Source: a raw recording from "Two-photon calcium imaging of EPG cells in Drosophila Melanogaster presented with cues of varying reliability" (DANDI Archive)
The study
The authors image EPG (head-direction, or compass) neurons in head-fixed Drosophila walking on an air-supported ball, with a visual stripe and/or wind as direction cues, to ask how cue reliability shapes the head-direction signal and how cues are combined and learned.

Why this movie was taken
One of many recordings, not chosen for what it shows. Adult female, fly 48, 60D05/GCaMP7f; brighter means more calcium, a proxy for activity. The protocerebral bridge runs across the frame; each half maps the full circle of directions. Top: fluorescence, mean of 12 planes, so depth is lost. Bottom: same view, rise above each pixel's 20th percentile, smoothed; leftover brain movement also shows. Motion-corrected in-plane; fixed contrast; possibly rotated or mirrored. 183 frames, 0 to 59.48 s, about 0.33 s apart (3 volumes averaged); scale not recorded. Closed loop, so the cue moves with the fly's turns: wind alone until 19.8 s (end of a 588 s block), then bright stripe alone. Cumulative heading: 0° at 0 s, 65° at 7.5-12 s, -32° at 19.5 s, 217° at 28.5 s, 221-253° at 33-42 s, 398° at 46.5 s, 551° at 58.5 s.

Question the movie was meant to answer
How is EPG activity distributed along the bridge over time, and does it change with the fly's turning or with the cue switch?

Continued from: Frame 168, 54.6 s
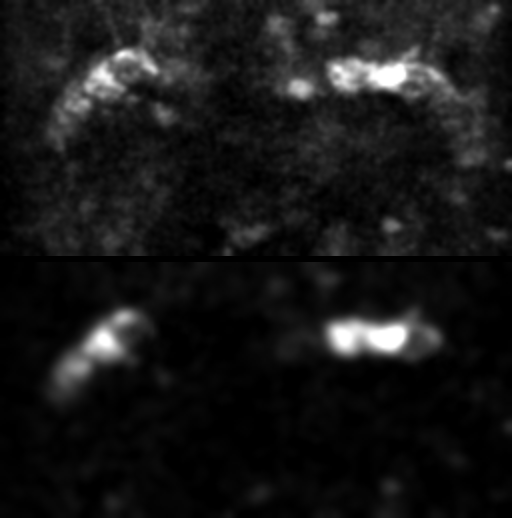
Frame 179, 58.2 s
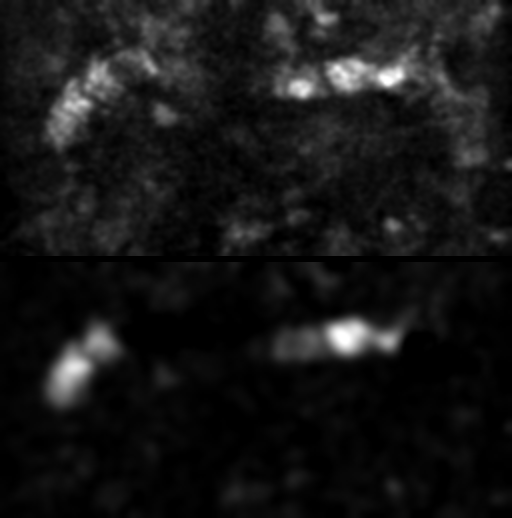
The compass stalls, slips partly backward, then advances by more than one glomerulus in both copies, while the fly's heading barely changes. Until 55.9 s both bumps dim around nearly fixed peaks. By 56.9 s, EPG activity has leaned back: the half that re-entered from its lateral end weakens medially and regains a lateral flank, while its partner spreads medially. This retreat is mostly undone by 57.5 s. By 58.2 s the first half's lead has passed to the medial glomerulus recruited at 53.9 s, with new activity reaching the compact spot, while its partner peaks near its lateral end and has lost its medial side.

Recorded heading is 568° at 54.0 s, 561° at 55.5 s, 565° at 57.0 s and 551° at 58.5 s, so turning does not explain the late advance unless the fly turned and returned between samples. The compass, left behind by the earlier fast turn, is probably catching up; visual ring neurons pulling it toward the stripe are a plausible cause.

Activity now resembles the lateral-medial pattern near 35.6 s, so the bump has circled most of the map while heading rose about 320°. The average match is near one-to-one, but the mismatch swung by over 100° on the way. Under wind the bump hardly followed turns of 65° and 97°, but so few turns cannot establish a cue effect.

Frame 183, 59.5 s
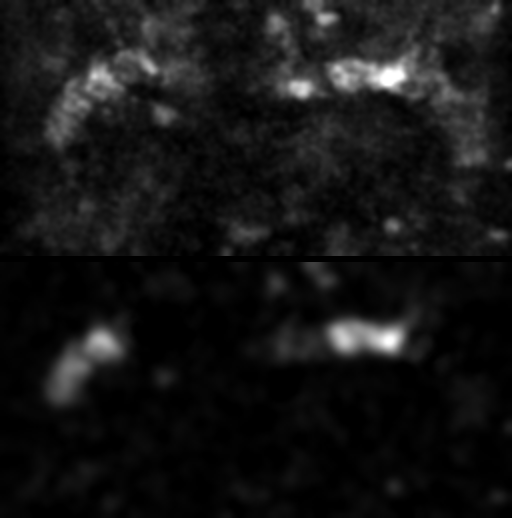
The compass swings back against its recent advance, by up to about one glomerulus in both copies, then settles partway. In the half that re-entered from its lateral end, EPG activity near the compact spot fades and the lead returns to the lateral neighbour. Its partner's lateral peak dims as the more medial glomerulus takes over. Most of this happens between 58.5 and 58.8 s, when both leading flanks briefly light up one glomerulus further. That overshoot has retreated by 59.2 s, and the bumps then hold, with the partner dimming.

PEN neurons probably relayed a brief counter-turn after heading reached 551° at 58.5 s; a correction toward the stripe is possible, since later heading is not given. Such swings make the near one-to-one tracking inferred at 58.2 s uncertain by roughly 45°.

Across the recording, the paired bumps move together, usually by handover between neighbours, and fade and recover in place. The cue switch caused no immediate jump.

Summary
EPG neurons hold one heading estimate as matched bumps of calcium in the two halves of the bridge. In other work, local excitation and broad inhibition sustain the bump, PEN neurons shift it with turning (PMC5440168), and ring neurons anchor it to cues.

Under wind, the bumps moved together as the fly turned toward 65° (5-6 s) but went back within a second, nearly fell silent while heading held (11.8 s), recovered in place by 13.7 s, and stayed there as the fly turned to -32°. They crossed the switch at 19.8 s without an immediate jump. Under the stripe, they made small back-and-forth swings (23-30 s), several matching recorded counter-turns, drifted, and wrapped around the end of the map (39-45 s), with both ends of each half active at 42.5 s. They then advanced in bursts, at 49.7 s passing close to their 0 s position, and ended past it at 59.5 s.

Movement was usually a handover: the leading glomerulus was recruited before the trailing one went quiet. PEN drive is the likely cause, but it was not imaged.

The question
The movie answers this partly. The distribution is clear: one bump per half, several glomeruli wide (0, 26.1, 49.7 and 59.5 s), or split across the map's ends when it wraps (42.5 s). Both copies move together. Position follows turning only partly. With the stripe, heading rose 583° from 19.5 s to 58.5 s and the bump advanced about 520°, counting 45° per glomerulus, but the mismatch swung by over 100°. Under wind, a 65° turn shifted it only briefly and a 97° turn back barely moved it. Heading every 1.5 s cannot explain every swing.

The cue switch caused no immediate jump. One copy dimmed by about a third for roughly a second, but both were at least as bright when the bump revisited its starting glomeruli at 49.7 s, so there was no lasting dimming. One switch, followed by a large turn, cannot separate a cue effect from turning.

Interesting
1. *The estimate survives near-silence.* Activity almost vanished by 11.8 s and returned in nearly the same glomeruli. Weak residual activity may hold it, or wind may restore it. In other recordings of the same dataset, fly 55 also dimmed while still, under stripe and under wind, and fly 50 under wind, so wind itself is not the cause. Fly 55 recovered its pattern after the first silence, but fly 50, still for over 10 s, came back elsewhere. The recovery is certain; its cause is not. Test: relate silence length to recovery error, with and without cues, or silence wind-pathway ring neurons.

2. *The compass lags, then catches up.* From 19.5 to 28.5 s heading rose 249°, but the bump moved about two glomeruli (80°); it then moved roughly three more (130°) by 42 s, while heading rose only 20°. The same happened after the burst at 52.5-54 s: heading rose 116° and the bump about 20°, followed by about 75° by 58.5 s with heading flat. Delayed anchoring to the stripe could explain this; confidence in the lag is moderate to high, in the cause low. Test: compute bump-heading offset frame by frame across many switches, including sham switches.

3. *Bump shape depends on location.* At 0 and 49.7 s, under different cues, one half has a sharp peak and the other a broader one. Local GCaMP7f expression or wiring could explain it. Confidence is moderate. Test: normalise by a calcium-independent marker and compare flies.

